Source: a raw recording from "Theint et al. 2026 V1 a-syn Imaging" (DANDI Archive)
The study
Lewy body dementias involve alpha-synuclein aggregates in cortical neurons and impaired visual perception. The authors injected primary visual cortex (V1) of Thy1-jRGECO1a mice with alpha-synuclein pre-formed fibrils, which seed aggregates, or a control solution, and imaged the awake mice through a cranial window over the following months.

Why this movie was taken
It is one of many recordings of spontaneous or visually evoked activity. Awake, head-fixed mouse 600, upper layers of V1, 4 months after injection; which injection is not stated. Two-photon imaging of the red calcium indicator jRGECO1a, brighter when neurons and their processes fire; it does not report aggregates. Left: fluorescence, fixed contrast. Right: the same field as dF/F above each pixel's 30th percentile, black 0% to white +60%; faint flickering grain is photon noise. By protocol, gratings drifting in one of 8 directions were shown to the opposite eye for 1 s, with 3 s gray between; onsets and directions are not in the file. Excerpt of a longer recording: 10 Hz, 4 raw frames averaged (0.4 s per frame), 150 frames, 0 to 59.6 s. Pixels 1.1 µm. Frames were rigidly aligned; motion in depth remains, and bleaching is uncorrected. The picture may be rotated or mirrored.

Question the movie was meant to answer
Does cortical alpha-synuclein pathology affect neuronal activity in V1 during visual stimulation, and if so how?

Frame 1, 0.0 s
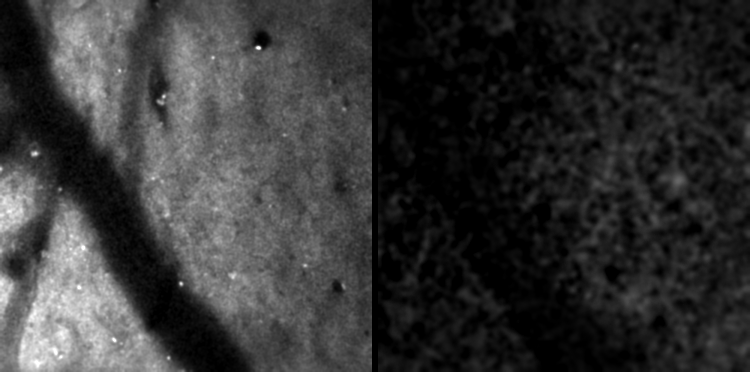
This patch of upper V1 is mostly neuropil, a felt of dendrites and axons from jRGECO1a-expressing, mainly excitatory Thy1 neurons; the even glow with almost no distinct cell bodies suggests a plane in or near layer 1, where the apical tufts of deeper pyramidal cells branch. A large vessel, nearly 70 µm wide and probably pial, crosses the tissue with thinner branches, dark because blood carries no indicator and absorbs light. The small bright puncta are probably lipofuscin or indicator trapped in lysosomes, which jRGECO1a is known to form in Thy1 lines [PMC6181368]; they cannot be read as synuclein aggregates.

When a neuron spikes, or a dendrite receives strong input, calcium enters through voltage-gated channels and NMDA receptors, binds the indicator and brightens it for a few hundred milliseconds. Drifting gratings should recruit orientation-tuned neurons and their processes, while arousal and locomotion can shift the whole network's gain. The study asks whether seeded synuclein pathology changes these responses, though this animal's injection is unknown.

At this moment the neuropil is modestly raised rather than at rest, and unevenly: about 8% above baseline in the tissue far from the large vessel, 2% in the wedge between vessels and almost nothing near the upper branch. No soma or dendrite stands out. Weak regional activity is plausible, but slight motion in depth or bleaching could add to it.

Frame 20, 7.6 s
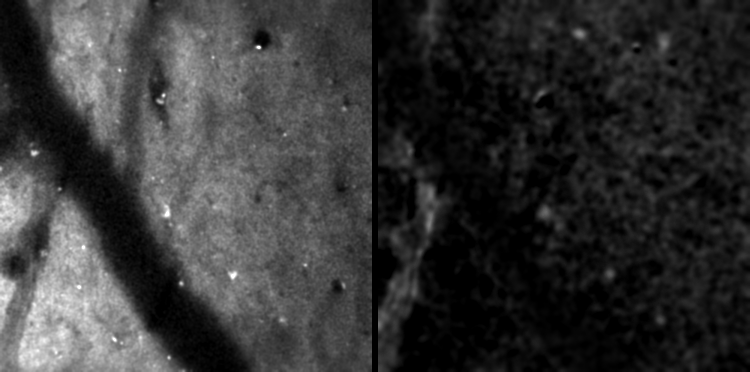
The neuropil rises and falls together rather than showing sustained firing of individual cells. It is weakly raised across most of the tissue at about 1.2 s, close to baseline by 4.0 s, and up again by about 7% on the broad side of the large vessel and 11% near the upper branch at 4.4 to 4.8 s. It then sinks into a deep lull, 8 to 12% below baseline on both sides of the vessel at 6.8 s, and recovers to about 5% by 7.6 s. Many dendrites and axons are probably sharing brief synaptic drive, with its withdrawal producing the lull. The two early rises are about 3.5 s apart, roughly a grating cycle, but two rises without stimulus times cannot separate visual drive from spontaneous or arousal-linked activity, or from small changes in depth.

At 7.6 s the brightest signal follows the edges of the branch vessel beside the large one, and some fixed puncta brighten or gain dark partners. This looks like the brain shifting, perhaps as the mouse moved, or the branch narrowing, rather than local firing. The weak neuropil rise at that moment is therefore hard to attribute to calcium. No soma or dendrite fires clearly.

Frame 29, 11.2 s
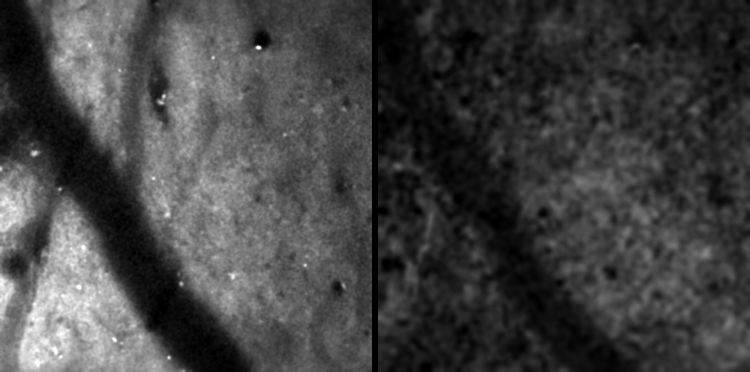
The neuropil goes through two shared rises separated by a quiet spell, the second the strongest so far. dF/F reaches about 10% on the broad side of the large vessel at 8.0 s, is gone by 8.8 s and stays low through 10.0 s. It then climbs from 10.4 s to about 14% at 11.2 s. This rise is uneven, about 15% in the far tissue against 6 to 8% near the upper branch and in the wedge, so it is not a simple change in overall brightness. Calcium entering many dendrites and axons together is the likely main cause, perhaps from visual or arousal-related input. Some depth shift contributes, because two stable puncta are dimmer and now appear as dark spots.

The rises at about 4.6, 8.0 and 11.2 s are a little over 3 s apart, shorter than the 4 s grating cycle, which weakens a purely visual explanation.

One compact source in the neuropil flashes at 8.0 s, about a third brighter than its surroundings, and faintly returns at 9.6 to 10.0 s. It could be a single active dendrite or small soma, although motion was still present at 8.0 s.

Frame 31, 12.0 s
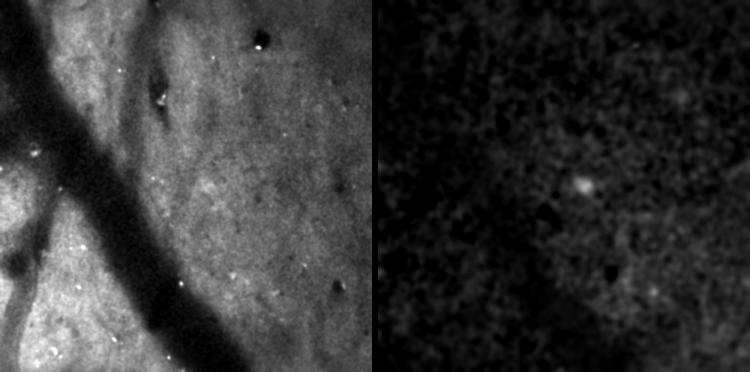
A single compact source in the neuropil now fires as the shared activity around it fades, the brightest local event so far. It is absent at 11.2 s, near its brightest at 11.6 s and dimmer but still active at 12.0 s. A fast rise and slower decay fit a burst of calcium entry, with jRGECO1a lagging as calcium is pumped out. The glow also appears in raw fluorescence and does not sit on a fixed punctum. Its blurred, roughly 20 µm extent could be a superficial soma, or a cluster of dendritic branches from one deeper pyramidal cell; its identity is a guess.

The broad-side neuropil falls to about half its peak by 12.0 s, from 14% to 6%, while the wedge and upper tissue are already near baseline. A fainter small spot lies farther along the large vessel's broad side. The shared rise has been above half its peak for about 1.5 s, which a 1 s grating could produce, but so could arousal. Dimmed puncta persist, so some depth shift remains.

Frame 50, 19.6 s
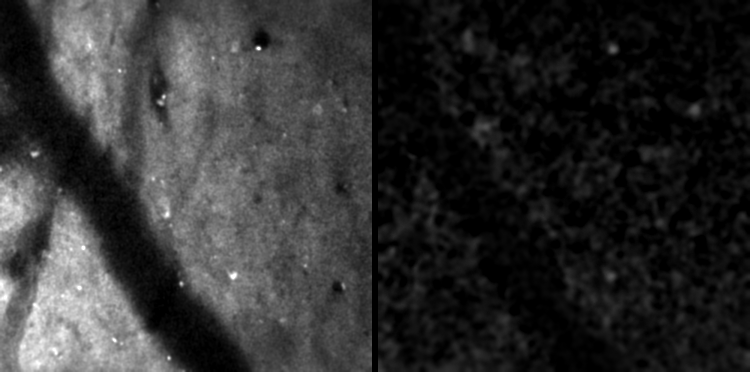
The network drops into a deep lull, broken by one brief rise, then returns to weak, sparse activity. The compact source is dark by 13.2 s, its glow having roughly halved within 0.6 s of its peak. Neuropil dF/F falls about 6% below baseline at 13.6 s, jumps to about 9% above it in the far tissue at 14.0 s but barely changes near the upper branch or in the wedge, and is 7% below baseline by 14.4 s. So short and regional a rise could be a brief synaptic volley, though tilt could mimic it. Weak rises follow at 15.6 and 17.2 s, the second strongest near the upper branch and in the wedge; puncta beside the large vessel brighten too, so depth motion probably contributes. By 18.4 s activity has mostly subsided.

The source that flashed at 8.0 s fires again at 14.8 s, over 40% brighter than its surroundings and less than half that 0.4 s later, with the neuropil almost silent. This is a clear local transient, probably one dendrite or small soma.

Small signals outlast the neuropil at 19.6 s: one spot next to the round dark profile and one farther from the large vessel, both also seen in raw fluorescence. They may be separate active processes. Another coincides with a stable punctum and is better explained by motion. Without stimulus times, none can be assigned to a grating.

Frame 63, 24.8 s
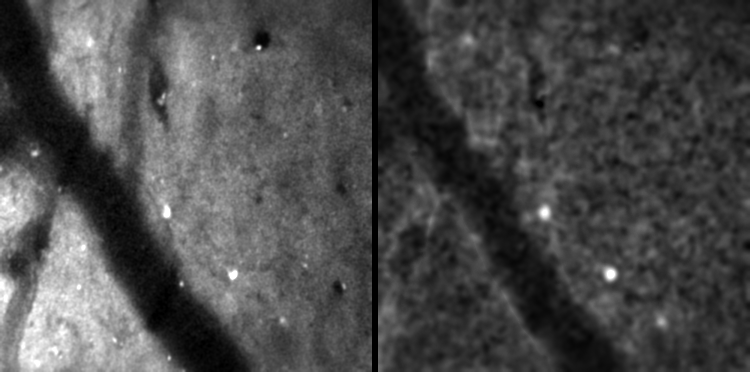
Several small puncta brighten before and then with a shared neuropil rise, and displacement probably accounts for much of their change. The neuropil is slightly below baseline at 20.4 s, with only a vessel edge standing out (probably a small displacement), rises about 6% by 21.2 s and dips again at 22.0 s. A punctum on the broad side of the large vessel brightens at 22.4 s. By 22.8 s the vessel-side punctum, one farther along, one between the large vessel and the upper branch, and one next to the round dark profile have all brightened too. These structures are bright at rest and lie up to a few hundred micrometres apart, so their common timing suits a change of focus better than separate calcium transients, though shared input to ascending dendrites is not excluded. The first fades through 24.0 s while the vessel-side one keeps growing, so any displacement is not uniform.

By 24.8 s neuropil on both sides of the vessel is raised by 13 to 16%, probably a widespread synaptic drive. Outlined vessel edges and a dimmed punctum elsewhere show that some displacement contributes, so part of the final brightening may be motion.

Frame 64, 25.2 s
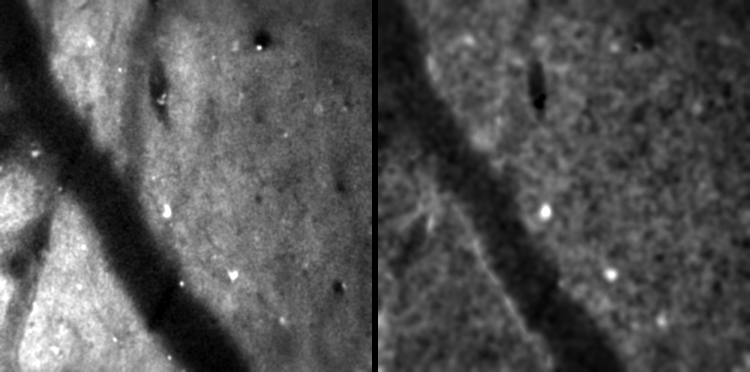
The shared neuropil rise strengthens to the largest so far, but the tissue is now clearly moving as well, so this is probably calcium entry and brain displacement together. dF/F reaches 16 to 21% on both sides of the large vessel, far more even than the regional rise at 11.2 s. Many dendrites and axons receiving a common drive could produce it, and arousal or movement could cause both the drive and the displacement. The darkness of the lumen does not help separate them, because its faint out-of-focus light brightens by a similar fraction.

The evidence for displacement is strong. The elongated dark profile beside the branch vessel, probably a small vessel, falls well below baseline along its length, and one flank of the large vessel gains a thin bright rim. The large vessel's width does not change measurably, which argues for a shift rather than dilation.

The punctum farther along the large vessel's broad side dims slightly and looks more notched in raw fluorescence, while the vessel-side one stays bright. Calcium decay could explain the dimming, but the altered outline suggests a different optical section, in keeping with the shared displacement inferred at 22.8 s.

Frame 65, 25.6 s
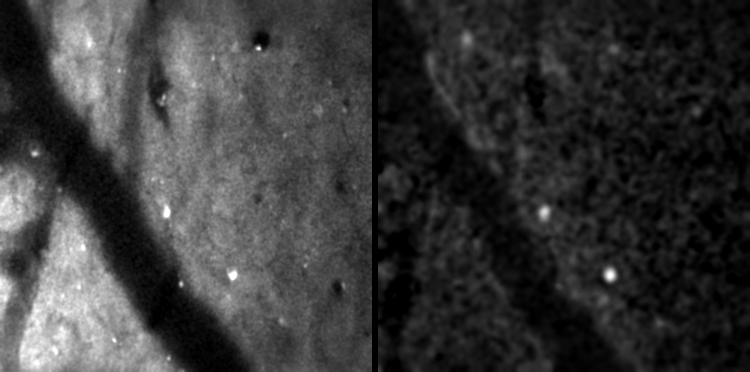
The shared neuropil signal loses about two-thirds of its strength within 0.4 s, from 18% to 6% on the broad side of the large vessel. The speed alone does not exclude calcium: somata in Thy1-jRGECO1a lines lose half their signal in 110 to 180 ms after a visual response [PMC6181368], so two or more half-decays fit into one frame. The slower decline after 11.2 s may then reflect input that tapered off. Displacement still contributes, because the tissue is visibly settling: the thin rim on one flank of the vessel fades while one appears along part of the opposite flank, as a sideways shift would produce, and the small elongated vessel profile remains partly below baseline.

Two puncta stay bright as the neuropil fades. The vessel-side one dims, while the farther one regains a compact, round outline, so its notched shape at 25.2 s was probably motion rather than calcium decay. Their persistence could reflect lingering calcium in separate dendrites, but bright structures still held closer to focus explain it more simply.

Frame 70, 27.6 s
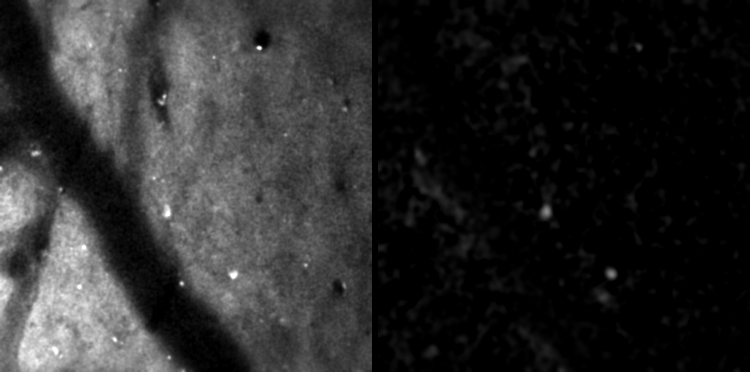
The neuropil goes quiet, rises together once more, then falls silent within one frame. dF/F is near baseline by 26.0 s on the broad side of the large vessel, climbs to about 8% there and 13% near the upper branch at 26.8 and 27.2 s, then drops slightly below baseline almost everywhere by 27.6 s. Shared synaptic input could explain both the two-frame climb and, given how fast jRGECO1a decays in these mice, the abrupt end. Displacement probably contributes too: the elongated vessel profile is partly below baseline during the rise, as at 25.2 s, which fits a return to a similar depth.

The two puncta also dim by 26.4 s, recover by 27.2 s and weaken at 27.6 s, roughly in step with the neuropil and with smaller puncta elsewhere. That supports common motion or common input rather than separate calcium transients. These peaks, about 2 s apart, do not simply follow one grating every 4 s.

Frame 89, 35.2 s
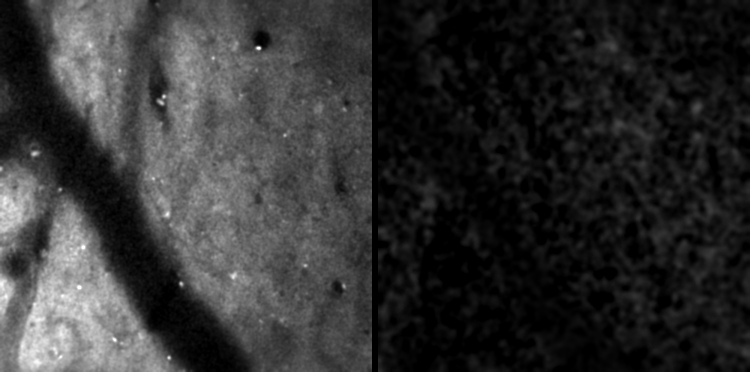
The network stays in a low, fluctuating state, with weak shared neuropil rises, one deep lull and no clear burst in any soma or dendrite. dF/F is slightly raised at 28.8 s, low at 30.0 s and about 5% up at 31.6 s. It then falls to roughly 9% below baseline on both sides of the large vessel by 32.4 s, one of the deepest lulls so far, and returns to 4% above it by 32.8 s. Loss and return of shared synaptic drive could produce this swing, though edges near the branch vessel brighten during several rises, so displacement still contributes. Activity is low at 33.6 s and weakly raised by 35.2 s, mainly on the broad side.

The puncta no longer change together. At 28.8 s the one between the large vessel and the upper branch brightens while the farther broad-side one dims; the latter then stands out at 30.0 s, and by 35.2 s it and the vessel-side one are weak in raw fluorescence. Separate calcium transients are possible, but the pattern also fits tissue that tilts as it shifts, bringing different puncta into focus at different moments.

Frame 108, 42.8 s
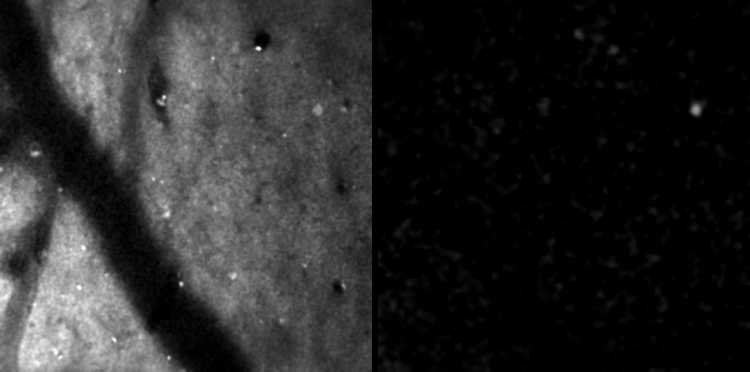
One compact source deep in the neuropil, well away from the large vessel, becomes active while the surrounding network falls silent. It is the spot seen at 19.6 s. It glows faintly at 35.2 s and on and off from 38.0 to 40.4 s, does not stand out at 41.6 s, and is clearly bright by 42.8 s, about a third above its surroundings and some 10 µm across, in raw fluorescence too. Repeated glow at one place suggests a single active unit, perhaps an apical dendrite seen end-on or a small superficial soma. Because it brightens when the neuropil is slightly below baseline, local spiking or dendritic input is likelier than shared drive, though a change of focus cannot be excluded. Two fainter spots near the round dark profile also outlast the neuropil.

Before this, the neuropil keeps its weak, irregular cycle: low at 36.4 to 36.8 s, raised by 38.0 s, and strongest at 39.6 s, about 10% in the far tissue against 4% near the upper branch. It is back near baseline at 40.4 s and slightly raised at 41.6 s. The uneven rises at 38.0 and 39.6 s could reflect input to only part of the tissue, or tilt. Rises of uneven size and spacing make any stimulus rhythm hard to recognise here.

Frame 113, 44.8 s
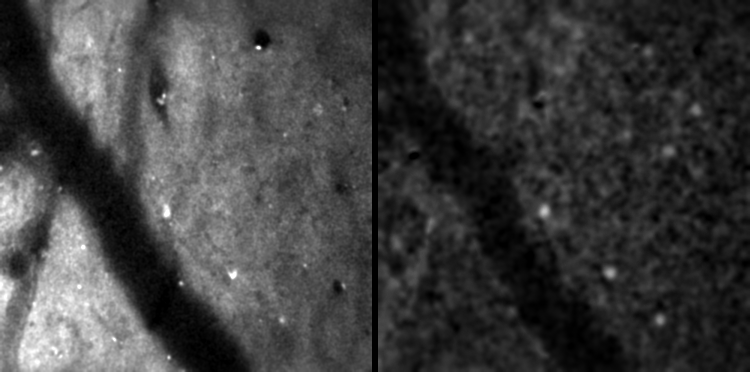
The quiet network gives way to an abrupt shared rise, probably synaptic drive and brain displacement together. First, the deep compact source stays active on its own: it dims from its 42.8 s peak, holds at a steady lower level from 43.2 to 44.0 s and is lost by 44.4 s, while the neuropil stays at or just below baseline. A plateau of about a second is long for an indicator that loses half its signal in under 0.2 s in these mice [PMC6181368], so repeated spikes or sustained dendritic input are likelier than passive clearance after one burst.

The neuropil stirs faintly at 44.4 s, then rises to 9 to 11% on both sides of the large vessel by 44.8 s. The two familiar puncta brighten at once, in raw fluorescence too, as does a third farther along. Common input is possible, but the farther punctum is notched again, as at 25.2 s, and the elongated vessel profile gains a dark spot in dF/F. The tissue has therefore probably returned to a similar depth, so motion likely explains much of the puncta's brightening. The compact source's return is similarly ambiguous, and so is a new glow at the site that flashed at 8.0 and 14.8 s.

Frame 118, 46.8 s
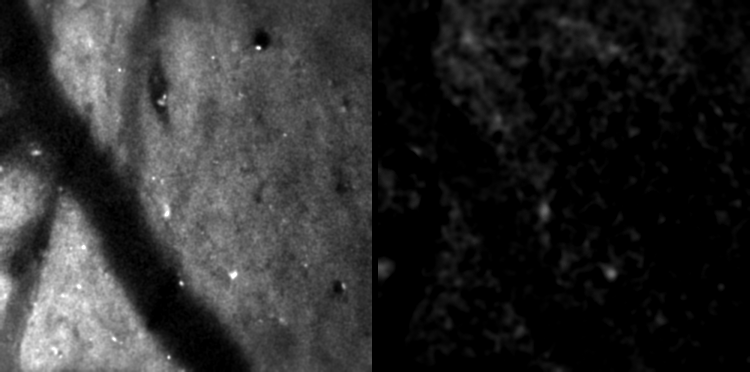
The network completes a shared rise of about 1.5 s and then falls silent, probably a brief synaptic drive with a depth shift on top. Neuropil dF/F stays raised on both sides of the large vessel, peaking at 45.6 s at about 12% on the broad side and 17% near the upper branch. It then declines in steps to at or below baseline by 46.8 s, except near the upper branch, where about 5% remains. A loss spread over more than a second suggests drive that tapers off, since jRGECO1a itself clears faster than this.

Displacement still contributes: a bright rim runs along the wedge-side flank of the large vessel at 45.2 s and fades by 46.0 s. The branch vessel beside the wedge drops below baseline from 45.6 s, as does the elongated profile. Activity-driven dilation of these small vessels is possible, but the large vessel keeps its width, and vessels darkening together while the tissue moves favour a new optical section.

The puncta peak at different times: the vessel-side one fades after 45.6 s, while the farther two peak sharply at 45.6 s, the middle one outlasting most of the neuropil. Separate dendritic transients or tilt could explain this.

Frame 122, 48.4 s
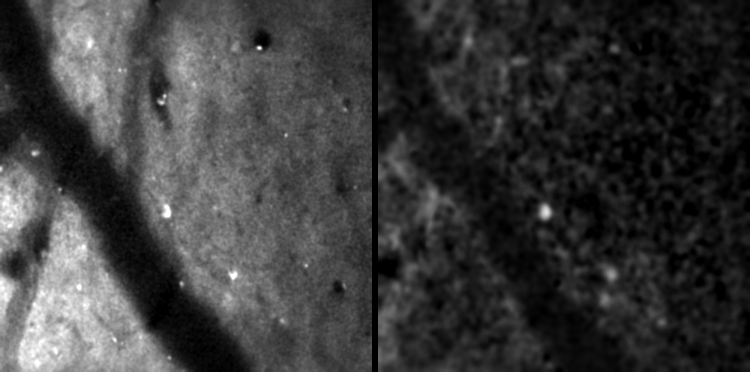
The neuropil passes through another lull and then recovers gradually, most strongly in the wedge and near the large vessel and upper branch. It reaches its low at 47.2 s, stirs by 47.6 s and climbs to about 10% there by 48.4 s, while the tissue farthest from the large vessel reaches only about 5%. A rise over about a second fits renewed synaptic drive and calcium entry, but its unevenness could mean stronger input to part of the tissue or a tilt.

Tilt or displacement is certainly involved by 48.4 s: a streak brightens where the branch vessel meets the large one, and part of that branch drops below baseline. The faint light in the lumen rises by as large a fraction as the nearby tissue, as expected for out-of-focus neuropil fluorescence.

The vessel-side punctum stays weakly raised throughout the lull, then brightens sharply at 48.4 s. A separate dendritic transient is possible, but the farther punctum brightens too and is notched again, as at 25.2 and 44.8 s, so a return to that depth is at least as likely.

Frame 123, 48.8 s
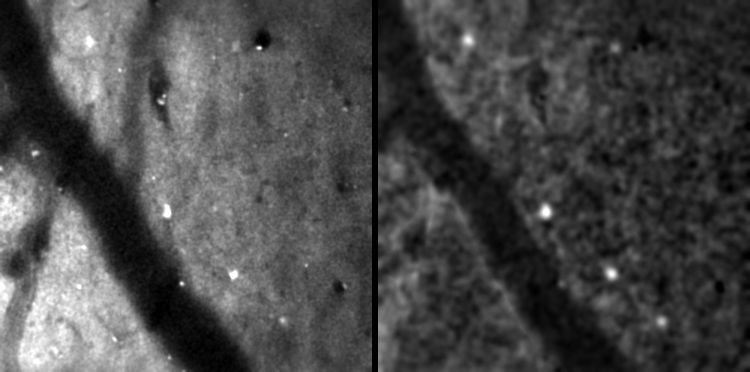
The shared neuropil rise now doubles in the region farthest from the large vessel, to about 11%, and reaches 14 to 19% in the wedge and near the upper branch. A common synaptic drive bringing calcium into many dendrites and axons is plausible. The spread weakens my suggestion that only part of the tissue receives stronger input; a delayed response or a relaxing tilt would also fit.

Displacement clearly continues. The elongated vessel profile falls below baseline along its length, and a thin rim appears on the wedge-side flank of the large vessel, while the darkened part of the wedge-side branch recovers.

The vessel-side punctum and the two farther along brighten together, as does another between the large vessel and the upper branch. Such synchrony across hundreds of micrometres favours a shared depth change over separate dendritic transients, although common input remains possible. The middle punctum also turns from notched to compact as it brightens, so its optical section has changed again since 48.4 s.

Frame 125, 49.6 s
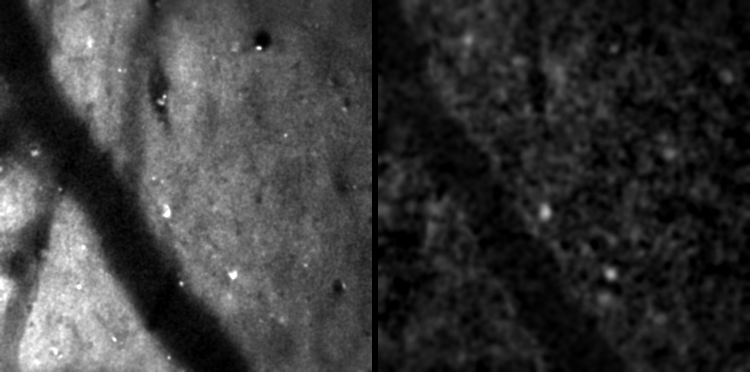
The shared neuropil rise holds through 49.2 s and then halves by 49.6 s, from about 12% to 6% on the broad side of the large vessel and from 17% to 10% near the upper branch. Calcium extrusion and jRGECO1a unbinding could do this within one frame in these mice. The tissue is also settling: at 49.2 s the rim on the wedge-side flank shrinks to a short segment and a streak stands out at the branch junction, and both fade by 49.6 s, so displacement may account for part of the loss.

The puncta separate again: the middle one dims by 49.2 s, while the vessel-side one and the one near the upper branch stay bright until then. This weakens the single, uniform depth change I favoured at 48.8 s; tilt or separate dendritic transients fit better. A diffuse spot beside the middle punctum, faintly present since 48.0 s, is clear at 49.2 s and still there as the neuropil fades. It may be an active dendrite, but it also glowed at 24.0 s while the puncta were bright, so a structure coming into focus is as likely.

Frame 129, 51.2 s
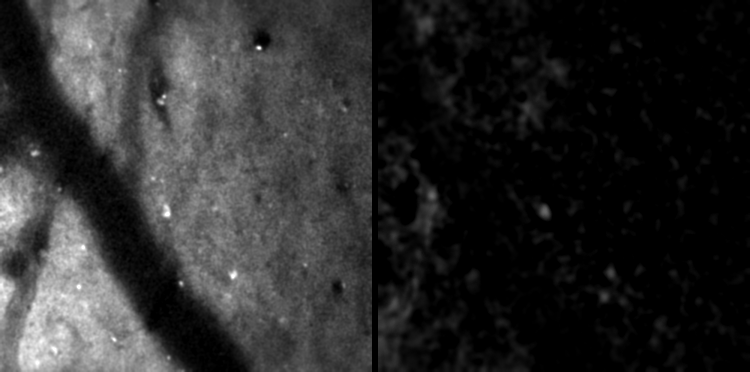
The network sinks into another lull while a few small structures stay bright. Broad-side neuropil dF/F falls to 2% at 50.0 s and near baseline by 50.4 s, lifts very slightly at 50.8 s, then drops just below baseline across most of the broad side by 51.2 s, while weak signal remains across the large vessel and near the upper branch. Calcium clearance could explain this small, uneven loss, but a dark patch with a bright edge appears beside the wedge-side branch, so tilt or displacement probably adds to it.

The diffuse spot beside the middle punctum does not simply decay. It is brightest at 50.0 to 50.4 s, over 20% above its surroundings, after the neuropil has faded, and weakens to about half that by 51.2 s. The middle punctum nearly disappears at 50.4 s and returns at 50.8 s. A second compact glow, beside the elongated vessel profile, peaks at the same two frames. Two spots about 250 µm apart peaking together while the middle punctum fades could be neurons sharing input, but a passing change of optical section explains all three changes at once. The vessel-side punctum outlasts the neuropil and dims from 50.8 s.

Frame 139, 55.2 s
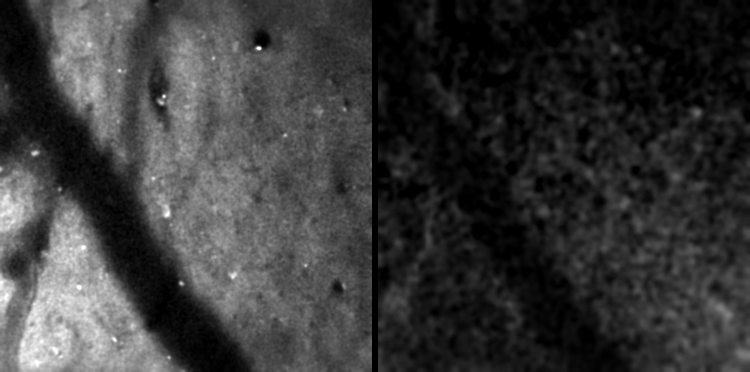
The network moves between weak shared rises and a lull. A small rise at 52.4 to 53.2 s begins mainly around the wedge and branch vessels, reaches only about 2% on the broad side, and gives way by 54.0 to 54.4 s to a dip about 6% below baseline. A larger rise then starts abruptly at 54.8 s and reaches 8% at 55.2 s. The first follows the rises near 44.8 and 48.8 s at roughly the grating interval, but the second comes too soon to continue that rhythm, so visual drive remains unproven.

At 55.2 s, neuropil dF/F is strongest far along the broad side, about 11%, and only 2% near the upper branch. So uneven a rise, like the one at 11.2 s, cannot be a general change in brightness. Regional synaptic drive is plausible, but tilt could also contribute: the branch vessel beside the wedge looks sharper, and familiar puncta are dim in raw fluorescence despite raised neuropil.

Earlier, the middle punctum brightens at 52.4 and 52.8 s while the vessel-side punctum stays weak. It is much weaker by 53.2 s and gone from dF/F by 54.4 s. A local dendritic transient or passing focus change could explain this.

